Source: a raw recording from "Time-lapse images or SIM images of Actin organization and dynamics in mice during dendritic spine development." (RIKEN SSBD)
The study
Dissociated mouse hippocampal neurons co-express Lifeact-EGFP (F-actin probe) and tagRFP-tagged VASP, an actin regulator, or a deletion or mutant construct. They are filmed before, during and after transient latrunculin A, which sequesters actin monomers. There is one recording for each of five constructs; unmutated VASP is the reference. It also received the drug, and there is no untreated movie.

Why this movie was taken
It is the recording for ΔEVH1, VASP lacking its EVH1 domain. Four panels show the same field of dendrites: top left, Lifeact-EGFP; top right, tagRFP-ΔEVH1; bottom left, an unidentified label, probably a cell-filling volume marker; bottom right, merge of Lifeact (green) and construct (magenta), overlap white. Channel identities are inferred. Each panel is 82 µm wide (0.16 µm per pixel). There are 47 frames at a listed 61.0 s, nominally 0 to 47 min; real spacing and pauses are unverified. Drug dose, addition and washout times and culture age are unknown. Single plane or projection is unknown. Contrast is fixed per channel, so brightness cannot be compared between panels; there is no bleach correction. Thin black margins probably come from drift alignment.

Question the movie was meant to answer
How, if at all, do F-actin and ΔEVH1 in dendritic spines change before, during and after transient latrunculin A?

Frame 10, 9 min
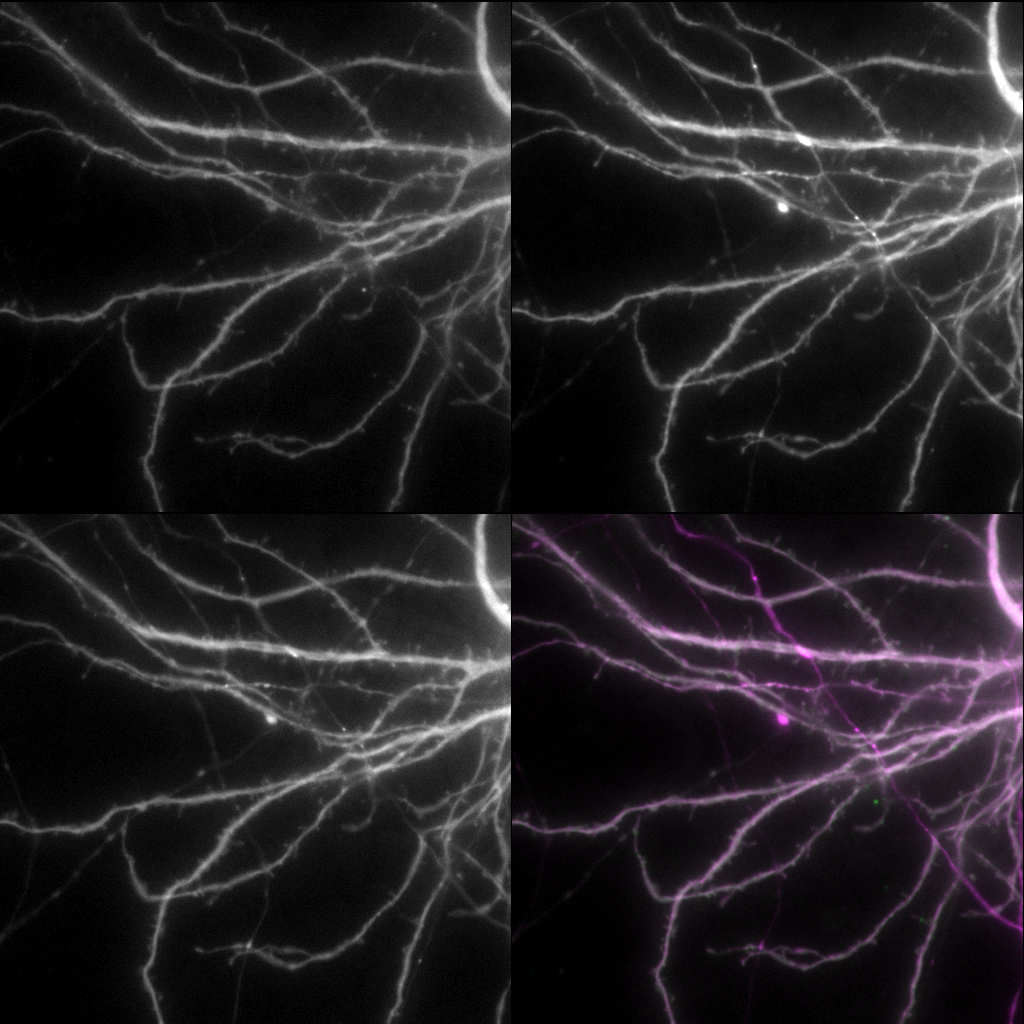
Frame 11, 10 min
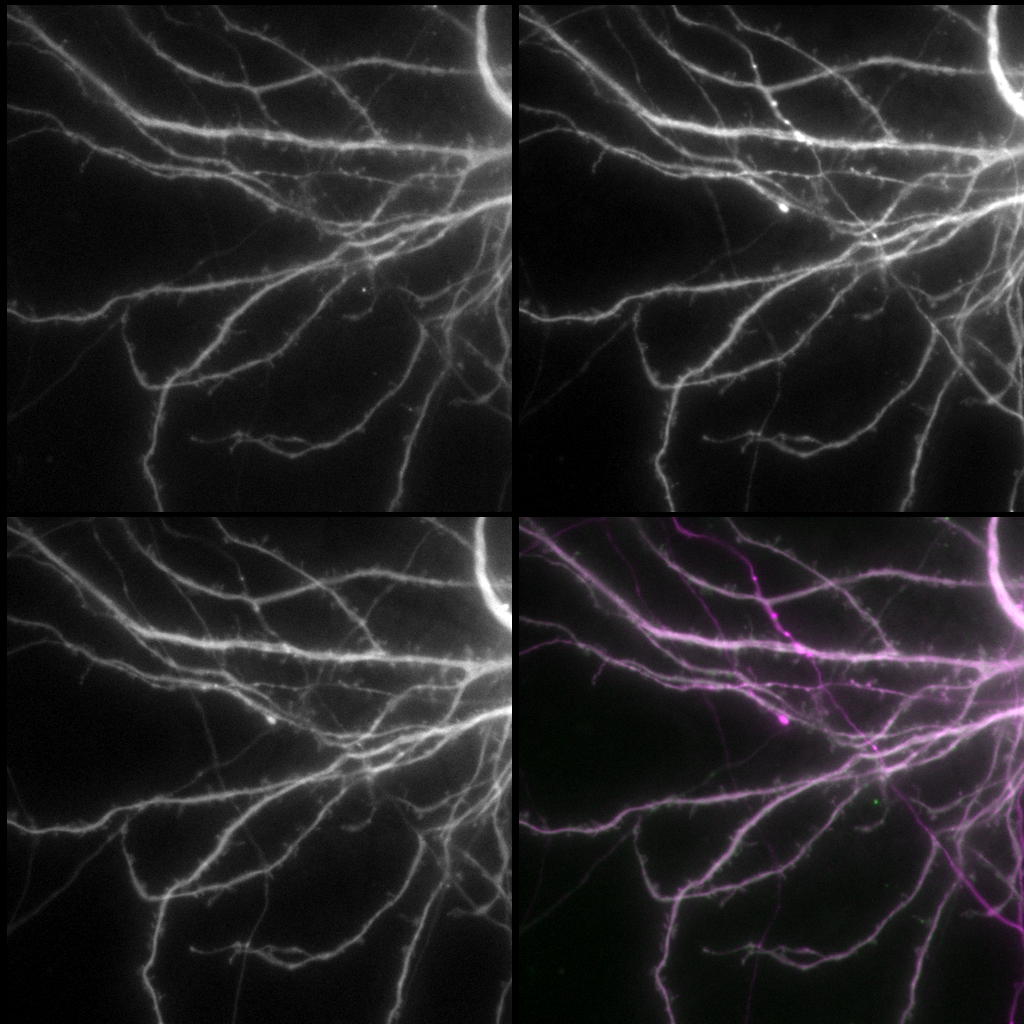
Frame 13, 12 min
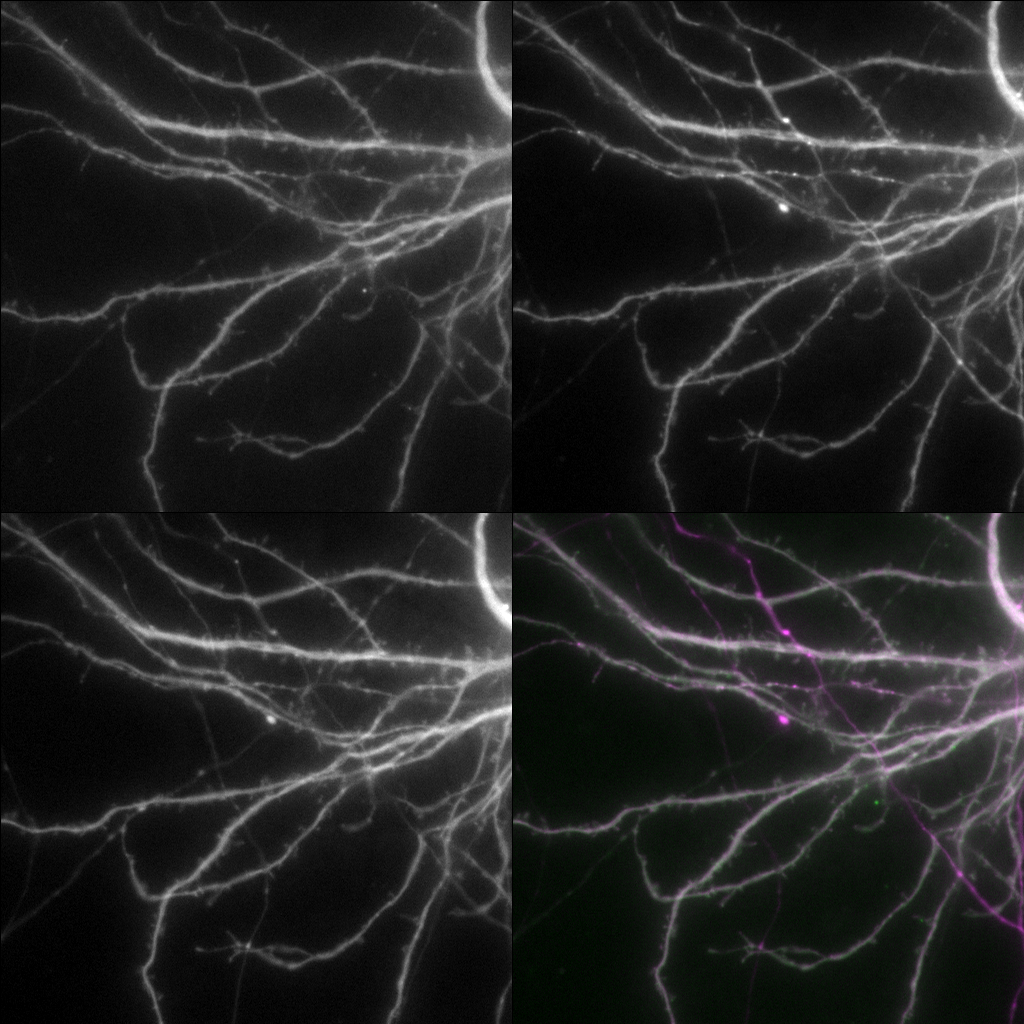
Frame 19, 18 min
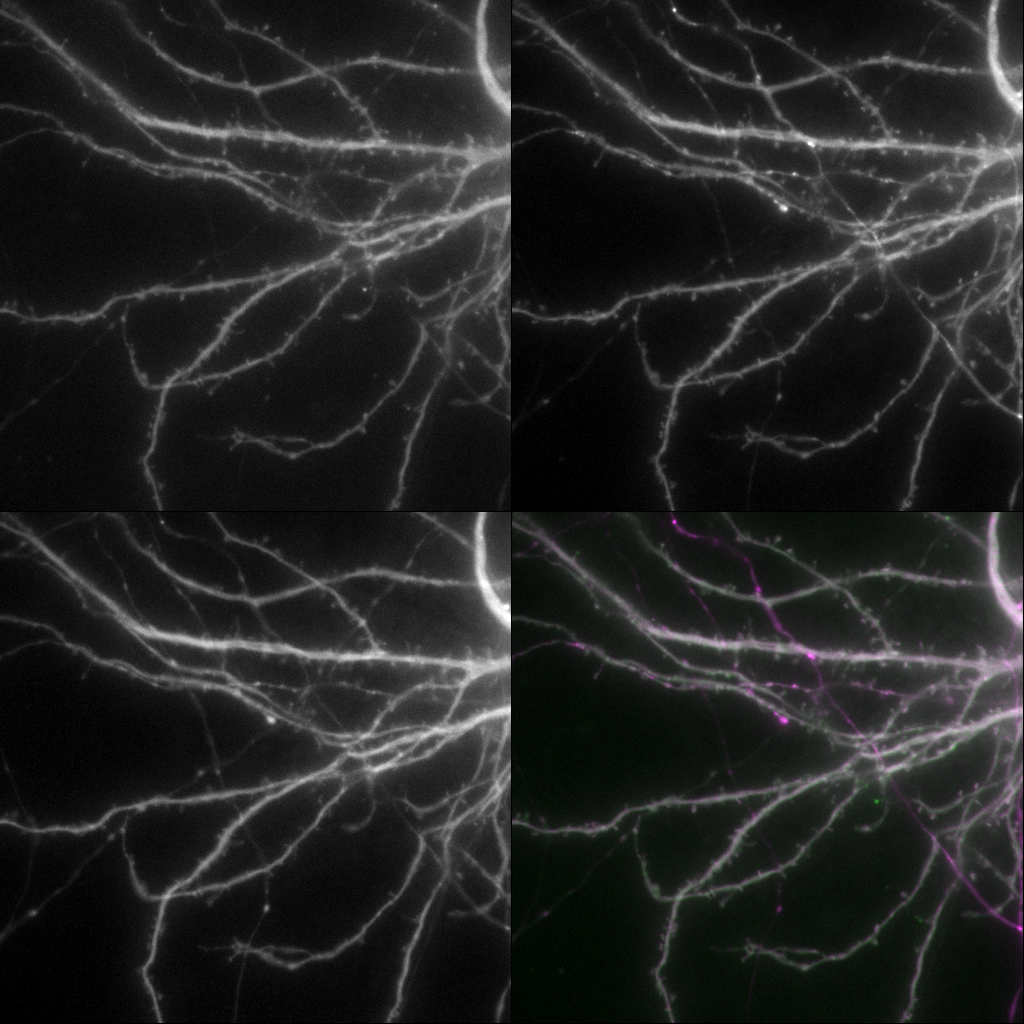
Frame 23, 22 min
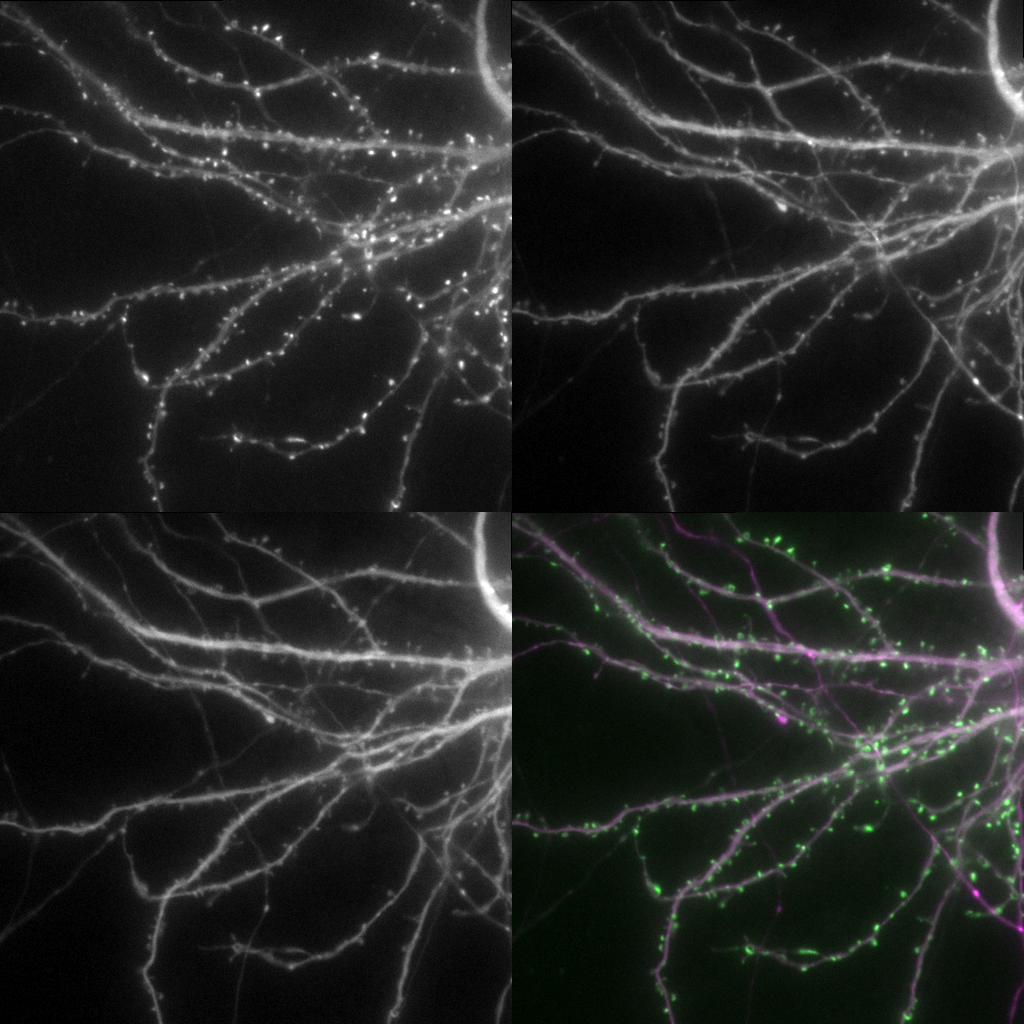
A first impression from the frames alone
ΔEVH1 becomes weakly enriched in spines before most F-actin returns, then falls back during the F-actin surge. Seen: the notes put ΔEVH1 in heads relative to the volume marker at about 1.02 at 10 min, 1.2 at 18 min and 1.26 at 20 min. It falls to 1.17 at 22 min while Lifeact/volume jumps from about 1.3 to 2.05. The enrichment therefore follows the onset of assembly and not the amount of filament. Inference: EVH2, with its monomer-binding and filament-binding sites and its tetramerisation, may hold the protein at nascent barbed ends while elongation is limited by monomer supply, then be diluted or displaced. Oligomerisation with endogenous VASP family proteins could also carry it in. The main caution is that shaft ΔEVH1 dims in the same minutes, which would raise a head-to-shaft ratio if heads dim less for photophysical reasons.

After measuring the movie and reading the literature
Truncated VASP re-enters spines before most actin
After an actin-blocking drug, a shortened form of the actin regulator VASP became enriched in 97 of 106 spine heads of one recording while only about an eighth of the actin filament signal had returned, and its later relative fall was mostly the heads swelling again, not the protein leaving.

Missing first: there is no tagRFP-alone control, no neuron lacking endogenous VASP family proteins, and one recording per construct. What follows is shown in these fields; its cause is inferred.

When latrunculin A dissolves spine actin, ΔEVH1-VASP becomes even: heads hold what their volume predicts (0.96-1.02). From frame 13-14 it becomes enriched in heads, in 97 of 106 during frames 15-21 (65 beyond twice their own noise). The median peaks at 1.44 at frame 21, when Lifeact/volume is 1.70 on its way to about 2.8. It then settles near 1.2. The observation is right and visible by eye. Its half-rise precedes Lifeact's in 69 of 88 heads, ties in 15 and follows in 4, by a median six frames; the volume marker shows no such lead. Volume-selected heads agree, and non-actin blobs stay flat.

Three qualifications go against a stronger reading. The early enrichment is largely relative: shaft construct drops 24%, and head construct exceeds its drug-period level in only 46 of 106 heads, although it does climb after frame 13. ΔEVH1 does not clearly precede the start of assembly: onsets are frames 13 and 14, and enrichment without any Lifeact rise is only 1.07. And the 'fall' is mostly not exit: absolute head construct is lower later in just 15 of 106 heads, as heads re-expand 1.2-1.3-fold. A milder late ratio fall occurs in ΔEVH2 too (92/133).

The other movies argue against plain photophysics. At matched low Lifeact, enrichment is 1.27 in ΔEVH1, 1.40 in VASP and 1.26 in the GAB mutant, but 1.02 in ΔEVH2 and 1.09 in GAB-mutant ΔCOCO. ΔEVH2 and ΔCOCO shafts dim too, but their heads dim equally. VASP leads in 108 of 137 heads; the GAB mutant barely (14 of 28), and ΔEVH2 not at all (25 first, 35 after of 103). In ΔEVH1, heads with more early Lifeact hold more construct (rho 0.77-0.92).

The simplest reading is EVH2-dependent retention on the first filaments, aided by tetramerisation, with about 12% of excess Lifeact back. Filament ends were not seen. The leading rival is mixed tetramers with endogenous family members (PMC4721544). The nearest paper, PMC9998662, found that ΔEVH1-EVL does not enrich at filopodium tips in EVL-knockout neurons, which keeps that rival alive.

The source paper was not found, and may already report early VASP entry. What was not found in print is the order in recovering spines and its loss without EVH2.

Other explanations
1. Carried in by endogenous VASP, Mena or EVL in mixed tetramers. For: VASP leads more clearly (Lifeact onset f16 against ratio onset f13); ΔCOCO is marginal; VASP mixes with VASP, Mena and EVL without bias (PMC4721544). Against, weakly: the link to early Lifeact is tight in ΔEVH1 (rho about 0.8-0.9) and looser in VASP (0.36-0.42). About 28%; may coexist with the best explanation.
2. Shaft dimming or photophysics. For: shaft construct drops 24% near the solution change and heads are only back at their floor. Against: ΔEVH2 and ΔCOCO shafts dim 20-22% and their heads dim as much (0.82, 0.81); non-actin blobs flat. In the GAB mutant, volume-selected heads dim less, 0.87-0.94, consistent with its enrichment; the 0.79 in a check came from a failed head selection and is discarded. About 7% as whole cause.
3. Volume-marker loss from shrunken heads (113 to 96, f13-20). Lifts both ratios, perhaps 15% with summed tracking. Against: head/shaft fold construct 1.27, Lifeact 1.19, volume 1.01, and ΔEVH2 stays 1.02 by the same measure. About 6% as whole cause.
4. Displacement from filaments during the surge, as the reader offered. Absolute head signal falls in only 15/106. About 10% for a sizeable exit.
5. Bleed-through from Lifeact: unlikely; in VASP the construct rises before Lifeact, and ΔEVH2 shows no construct rise with full Lifeact recovery.

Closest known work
Nearest, PMC9998662 (opened): domain dissection of EVL, a VASP relative, in dendritic filopodia of cortical neurons. Same: Ena/VASP mutants with Lifeact in dendritic protrusions; GAB site dispensable for function. Differs: in EVL-knockout neurons ΔEVH1-EVL does not enrich at tips; no latrunculin recovery, no ordering against F-actin.
PMC4543927 (opened): states that stable membrane localisation needs EVH1 and EVH2 and that capping barbed ends displaces Ena/VASP; lamellipodia, not spines.
PMC4721544 (opened): VASP forms mixed tetramers without bias; supports rival 1; no spines.
PMC5070803 (opened): formin DAAM1 at sites of actin regrowth after latrunculin A washout; non-neuronal.
Left as new: the order in recovering spines, and its loss without EVH2. A 2010 study of VASP in spines is recalled from memory only; a check did not find it.

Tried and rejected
Exit of ΔEVH1 as the main cause of the fall: absolute head signal falls in 15/106. Shaft dimming as sole cause: ΔEVH2 and ΔCOCO. Selection by Lifeact: volume-only selection agrees. Noise bias in timing: the first test used the noisy maximum; repeated with half of the late level and with ΔEVH2, ΔCOCO and the volume marker as negative controls, none of which leads. Tracking: a check. Gamma: a check. Lifeact-based selection failed in the GAB-mutant movie (pre-drug Lifeact/volume 1.37); its 31 volume-selected heads (2.48) were used instead.
Could the processing produce it? Unknown projection or plane, 8-bit gamma display and clipped background could change sizes of the ratios, and channels are probably sequential (head movement adds noise). They apply alike to the ΔEVH2 movie, which shows nothing, so they are unlikely to create the difference, but field and cell differ between movies.

